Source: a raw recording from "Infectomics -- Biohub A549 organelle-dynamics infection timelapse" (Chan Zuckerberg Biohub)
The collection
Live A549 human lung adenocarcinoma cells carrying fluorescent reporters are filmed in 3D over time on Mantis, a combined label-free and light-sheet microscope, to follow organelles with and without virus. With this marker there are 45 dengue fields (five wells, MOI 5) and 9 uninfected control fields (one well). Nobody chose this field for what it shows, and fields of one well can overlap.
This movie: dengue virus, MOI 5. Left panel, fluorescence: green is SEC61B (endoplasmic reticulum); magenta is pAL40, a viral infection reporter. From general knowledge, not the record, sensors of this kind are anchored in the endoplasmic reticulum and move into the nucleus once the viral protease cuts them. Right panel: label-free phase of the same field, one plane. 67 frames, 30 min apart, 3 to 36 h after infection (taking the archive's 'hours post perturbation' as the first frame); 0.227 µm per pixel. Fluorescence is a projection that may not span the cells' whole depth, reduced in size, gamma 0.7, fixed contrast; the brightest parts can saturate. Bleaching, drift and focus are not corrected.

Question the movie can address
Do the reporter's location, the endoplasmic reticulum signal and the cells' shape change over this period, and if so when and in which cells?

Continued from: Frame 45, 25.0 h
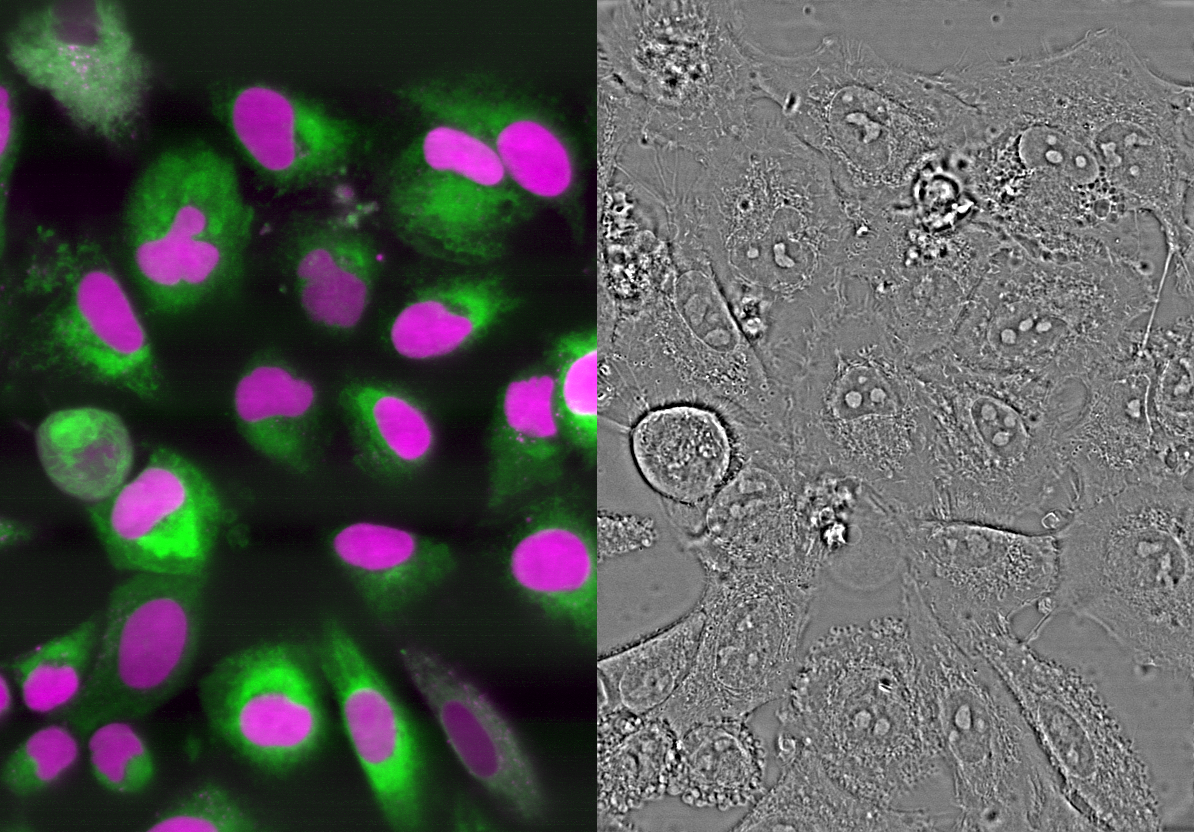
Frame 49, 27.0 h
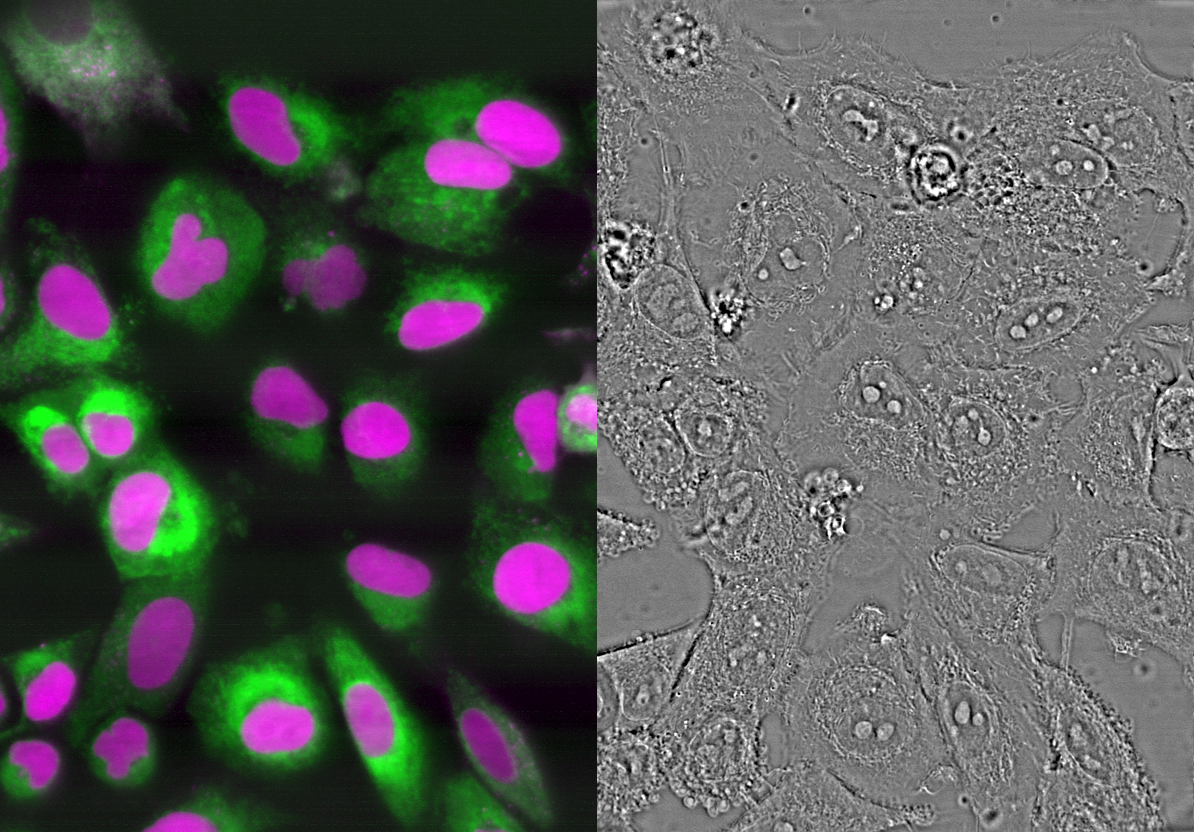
Division again outpaces death: the rounded left cell was mitotic, and the right-edge cell with the very bright nucleus follows it. The left cell stays spherical at 25.5 h and is two daughters with small nuclei by 26.0 h; by 27.0 h these have respread and refilled with pAL40, and SEC61B is packed beside them. The right-edge cell keeps an intact nucleus until 26.0 h, is round with dispersed pAL40 at 26.5 h, and by 27.0 h shows a compact, refilling nucleus, probably one daughter, with any sister out of view. Even very strong nuclear reporter does not prevent mitotic entry.

The elongated lower right cell now converts: from 25.0 to 27.0 h its nuclear pAL40 rises by more than half while its cytoplasmic haze fades. Its nucleus hardly changes in size, so compaction cannot explain this, and release with import is the better reading. The top-left corner cell remains unconverted.

In the upper-right cell, the dense SEC61B region spreads into a speckled field from 26.0 h, perhaps small ER clusters, though a focus change is possible. I see no new death.

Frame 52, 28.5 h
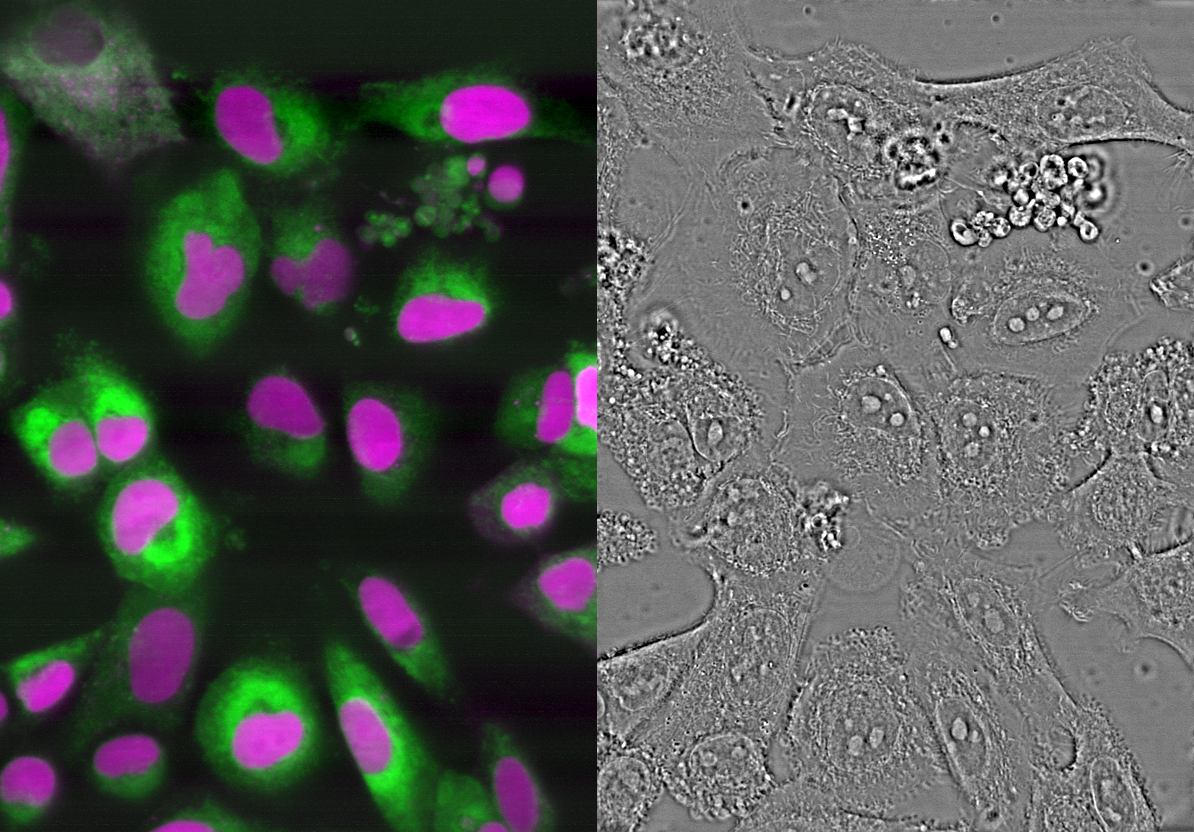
Another reporter-positive cell dies while another divides. The upper-right cell with speckled SEC61B still has an intact nucleus at 28.0 h, though its margin has drawn in. By 28.5 h it is a cluster of SEC61B-bearing bodies, with pAL40 in two round fragments, a pattern typical of apoptosis. It is the sister of the upper central cell lost at 23.0 h, so two daughters of one positive mother die more than 5 h apart. Its speckling from 26.0 h therefore looks more like real ER change, perhaps stress, than focus, though one case cannot establish cause. The surviving neighbour now extends alone across that area.

The lower right cell that converted around 15 to 17 h disperses its nuclear pAL40 at 28.0 h, held by retraction fibres. By 28.5 h, two smaller cells with bright, compact nuclei fit daughters that have re-imported reporter.

The elongated lower right nucleus holds the level it reached by 26.5 to 27.0 h while its cytoplasmic haze keeps falling, so most of its reporter is now nuclear; the top-left corner cell remains unconverted. A lobed lower-left nucleus becomes oval, so lobing can reverse. One left-hand cell flattens against the left edge, then disappears by 28.5 h; exit or death is unresolved.

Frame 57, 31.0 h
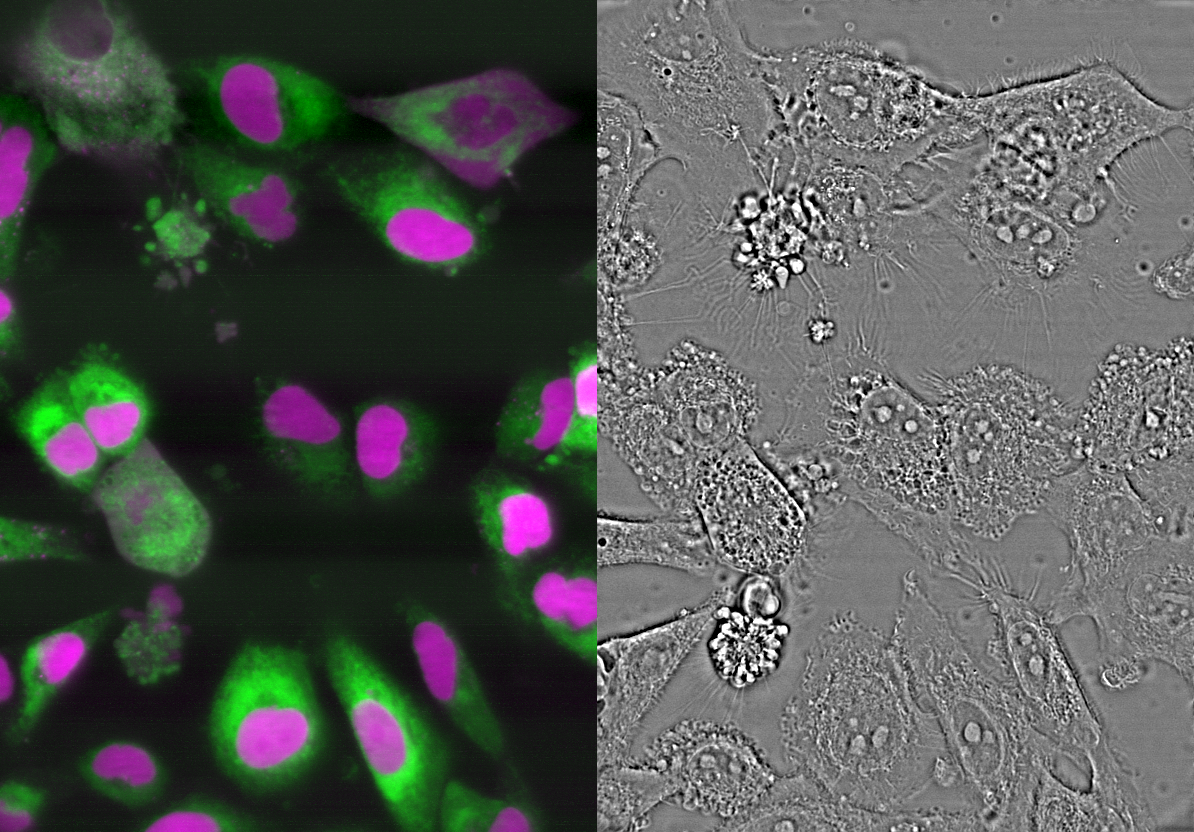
Two reporter-positive cells die, probably by apoptosis, while two others disperse their nuclear pAL40, probably as they enter mitosis. The large upper-left daughter is spread with its lobed nucleus at 29.5 h, but by 30.0 h it is a cluster of SEC61B-bearing bodies, and its pAL40 remnant fades by 30.5 h. Its smoother ER since 24 h did not mean lasting recovery. A lower-left cell with a dim, oval nucleus narrows at 30.5 h and breaks up by 31.0 h, so neither lobing nor bright reporter is required.

In the crescent-ER left cell, dense granules or vacuoles fill the cytoplasm at 30.5 h; by 31.0 h pAL40 leaves the nucleus and SEC61B turns diffuse. The top-right cell's very bright nucleus empties into its cytoplasm by 31.0 h while it remains spread and unblebbed. Dispersal with an intact outline matches earlier mitotic entries here and differs from the blebbed collapse of dying cells, though neither has yet divided and a failing nuclear envelope is not excluded.

The top-left corner cell stays unconverted and intact, consistent with death linked to infection but only one example.

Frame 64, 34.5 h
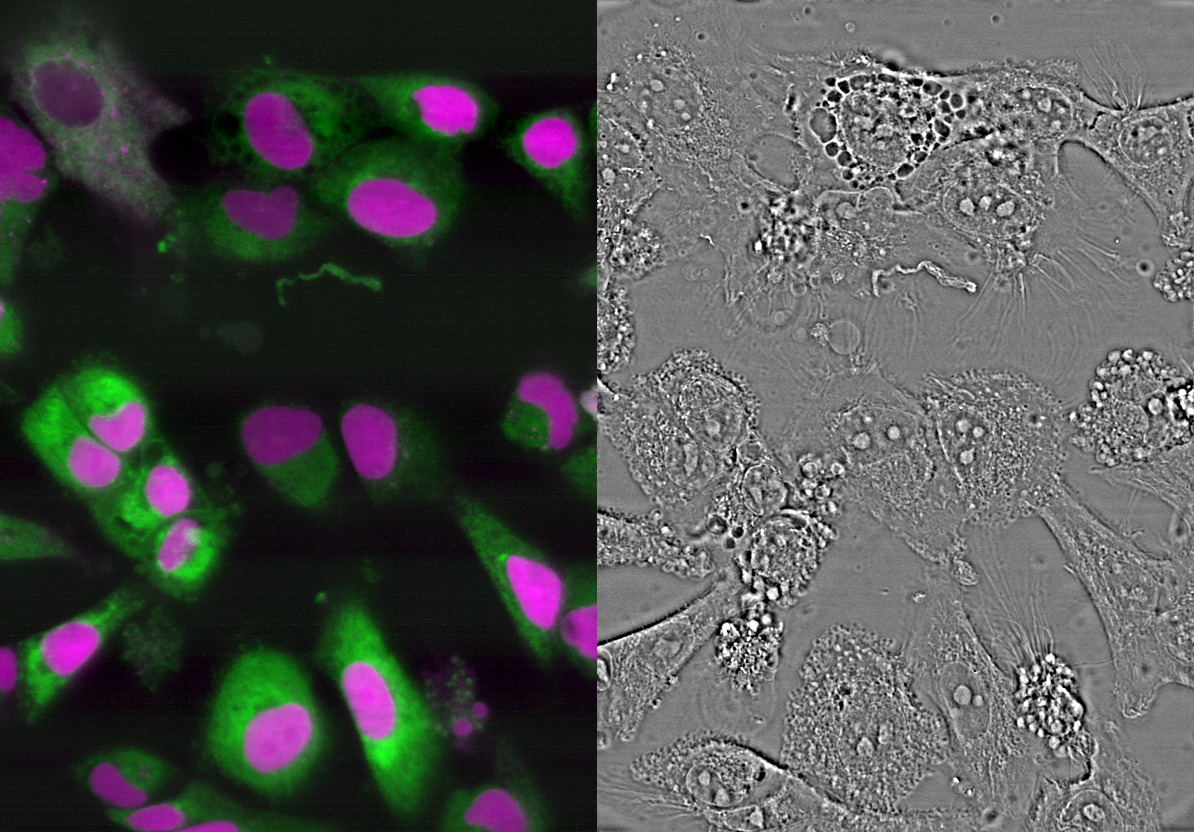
Both cells that dispersed their nuclear reporter at 31.0 h complete mitosis. The top-right cell is two linked round bodies by 31.5 h and two daughters with bright pAL40 nuclei by 32.0 h. The crescent-ER left cell rounds at 31.5 h, splits by 32.0 h, and its daughters have refilled nuclei and dense SEC61B by 33.0 h.

Death continues alongside: a reporter-positive lower right cell is a blebbed cluster by 33.0 h with fragmented pAL40, again resembling apoptosis. It is one of the daughters born from the right-of-centre cell at 13.5 to 14.0 h, which has since moved down into this region, and not the late-converting elongated cell, which had slipped to the bottom edge. A right-edge cell also becomes heavily blebbed, its fate unresolved.

The upper cell fills with large vacuoles, obvious by 32.0 h, that SEC61B surrounds but does not fill, while its nucleus stays intact. Swollen endosomes or dilated ER would fit; an ER stress or viral cause is a guess. A SEC61B-bearing strand without evident pAL40, mobile between frames, appears by 33.5 h, probably a shed cell fragment.

The top-left corner nucleus stands out slightly more because its haze thins; its own signal does not rise, so it remains unconverted.

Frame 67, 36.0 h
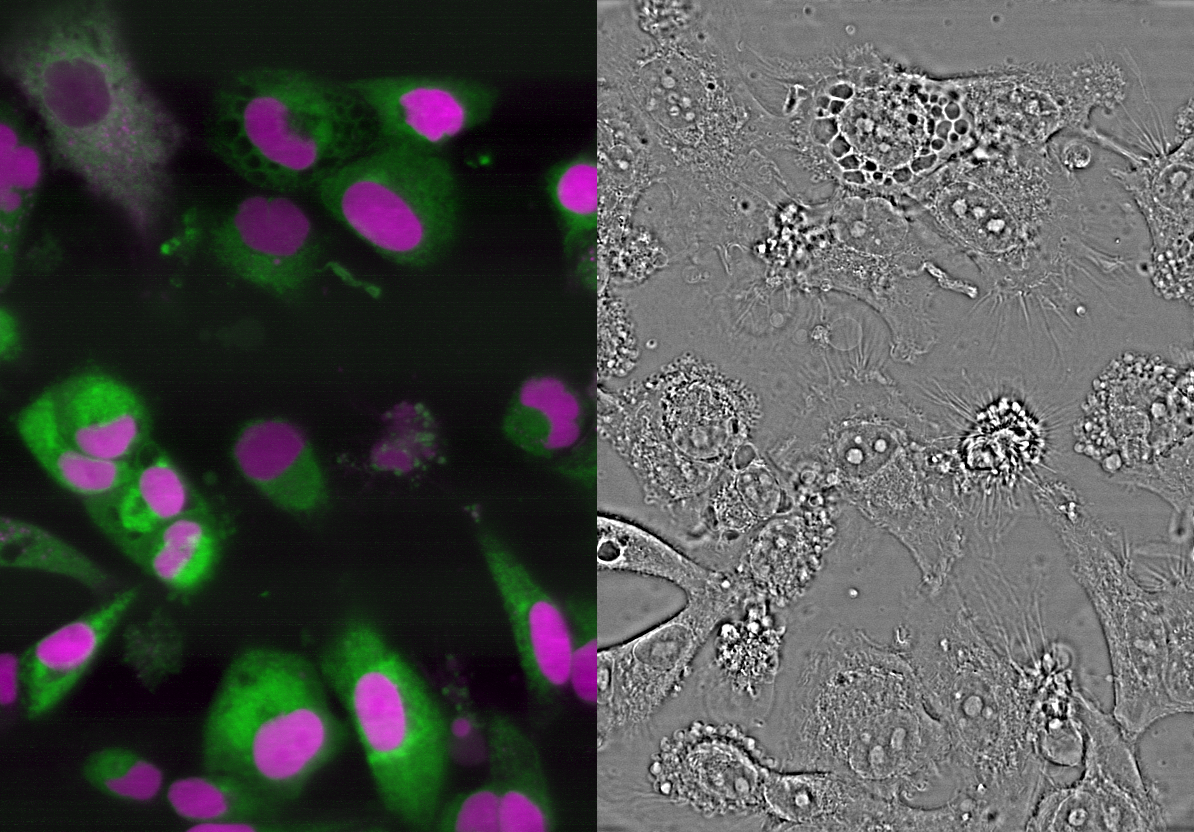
Another reporter-positive cell dies, probably by apoptosis, and this time the order of events is visible. The right-hand cell of the central pair is spread at 34.5 h. By 35.0 h it has contracted, its SEC61B has broken into blebs, and its shrunken, pinched nucleus still holds pAL40. The reporter disperses only by 35.5 h, so here nuclear compaction precedes loss of confinement. It is the sister of the lower right cell lost at 33.0 h: both daughters of the early-converting right-of-centre cell die about 20 h after their birth. Its dimmer but still positive left-hand neighbour survives.

In the vacuolated upper cell, the vacuoles enlarge into a honeycomb separated by thin SEC61B-marked walls, and the nucleus becomes indented around dense ER, yet keeps its pAL40. The blebbed right-edge cell also retains a filled nucleus, so blebbing need not mean immediate death. A lower-left cell now gains a vesicle-studded margin.

The top-left corner nucleus stays darker than its haze, without any rise.

Overall, nuclear pAL40 rises asynchronously from about 8.5 h and clear deaths of reporter-positive cells begin at 21.5 h. Uninfected fields of the same experiment show neither the nuclear rise nor such deaths, which makes infection the likely cause, although they come from a single well.

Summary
A549 cells make and fold new proteins at the SEC61B-marked ER, which dengue also uses for replication. At 3 h, pAL40 is mainly an ER-like cytoplasmic haze with some bright puncta and weak nuclear signal, as in uninfected cells. From about 8.5 h it rises asynchronously in undivided nuclei while the haze falls; about two thirds of nuclei exceed their cytoplasm by 10.5 h and nearly all by 13 h. This probably reflects NS2B-NS3 cleavage and nuclear import; a similar reporter starts to move about 8 h after dengue infection of U2OS cells [PMC9640912]. One lower right cell converts at about 14.5 to 17 h, its elongated neighbour only at about 24 to 27 h, and the top-left corner cell, seen clearly from 25 h, never does.

The cell cycle continues throughout. Mitosis disperses nuclear pAL40, and daughters regain it within about half an hour to an hour, probably largely by re-import. From 21.5 h, nine reporter-positive cells collapse into blebbed bodies, probably by apoptosis, usually within 30 minutes; a blebbed cluster of unknown reporter state appears at the top-left corner by 21.0 h. SEC61B-marked ER becomes patchy, fingered or vacuolated in individual cells, sometimes reversibly. Many reporter-positive cells remain intact at 36 h.

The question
Largely answered. Reporter relocation is clear: compare 3.0 h with 13.0 and 19.5 h, using the late-converting lower right cell as an internal reference. Undivided cells at 8.0 to 10.5 h and 14.0 to 17.0 h are the best evidence for import, although nuclear thickness affects brightness. In three uninfected fields examined, nuclei stay dark to 36 h, while two other infected fields show the same rise. Positive nuclei dim by about a third from 23 to 36 h; bleaching is not corrected, so this need not mean less cleavage.

Dense SEC61B patches are still local, but they are not random: they increase from about 15.5 h and around 19 to 25 h cover roughly 1 to 2% of the cell area in the three infected fields, against about 0.1 to 0.7% in the uninfected ones. Flaviviruses, dengue included, concentrate ER in perinuclear replication compartments [PMC10754076], but SEC61B alone does not identify them. Mitotic rounding occurs from 3.5 h, whereas lasting collapse of positive cells begins at 21.5 h (also 22.0, 23.0, 23.5, 28.5, 30.0, 31.0, 33.0 and 35.0 h). The uninfected fields show no such wave of collapse, so infection is the likely cause of the deaths and probably of the ER change. The uninfected fields come from one well, most cells here are positive, and nothing marks virus directly, so the link within single cells remains indirect.

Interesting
1. Reporter-positive cells divide, and daughters inherit the nuclear signal (19.0 to 19.5 h, 31.0 to 32.0 h). Dengue may permit mitosis, and some positive daughters may carry reporter cleaved in their mother. Seven of the nine cells that die are daughters born in view between about 11 and 19 h, including both sisters of three mothers, lost 3 to 22 h after birth. Division thus does not rescue a cell; whether it adds risk is unknown, because many survivors are daughters too. Lineage tracking with NS3 staining and a cleavage-resistant pAL40 would separate inheritance from new cleavage.

2. Nuclei become lobed around dense ER, sometimes reversibly (19.5 to 28.5 h). ER or cytoskeletal crowding, or post-mitotic reassembly, could bend the envelope. The shape change is clear; its cause is uncertain, it does not predict death reliably, and some uninfected nuclei are lobed as well. Counting lobed nuclei in infected and uninfected fields, with lamin, microtubules and double-stranded RNA imaged, would test this.

3. One upper cell fills with vacuoles separated by SEC61B-marked walls, while its nucleus keeps pAL40 (from about 31.5 h, a honeycomb by 36.0 h). Dilated ER, swollen endosomes or a paraptosis-like state are possible. The vacuoles are certain, their identity a guess. An ER-lumen marker, an endosomal marker and electron microscopy would distinguish these.

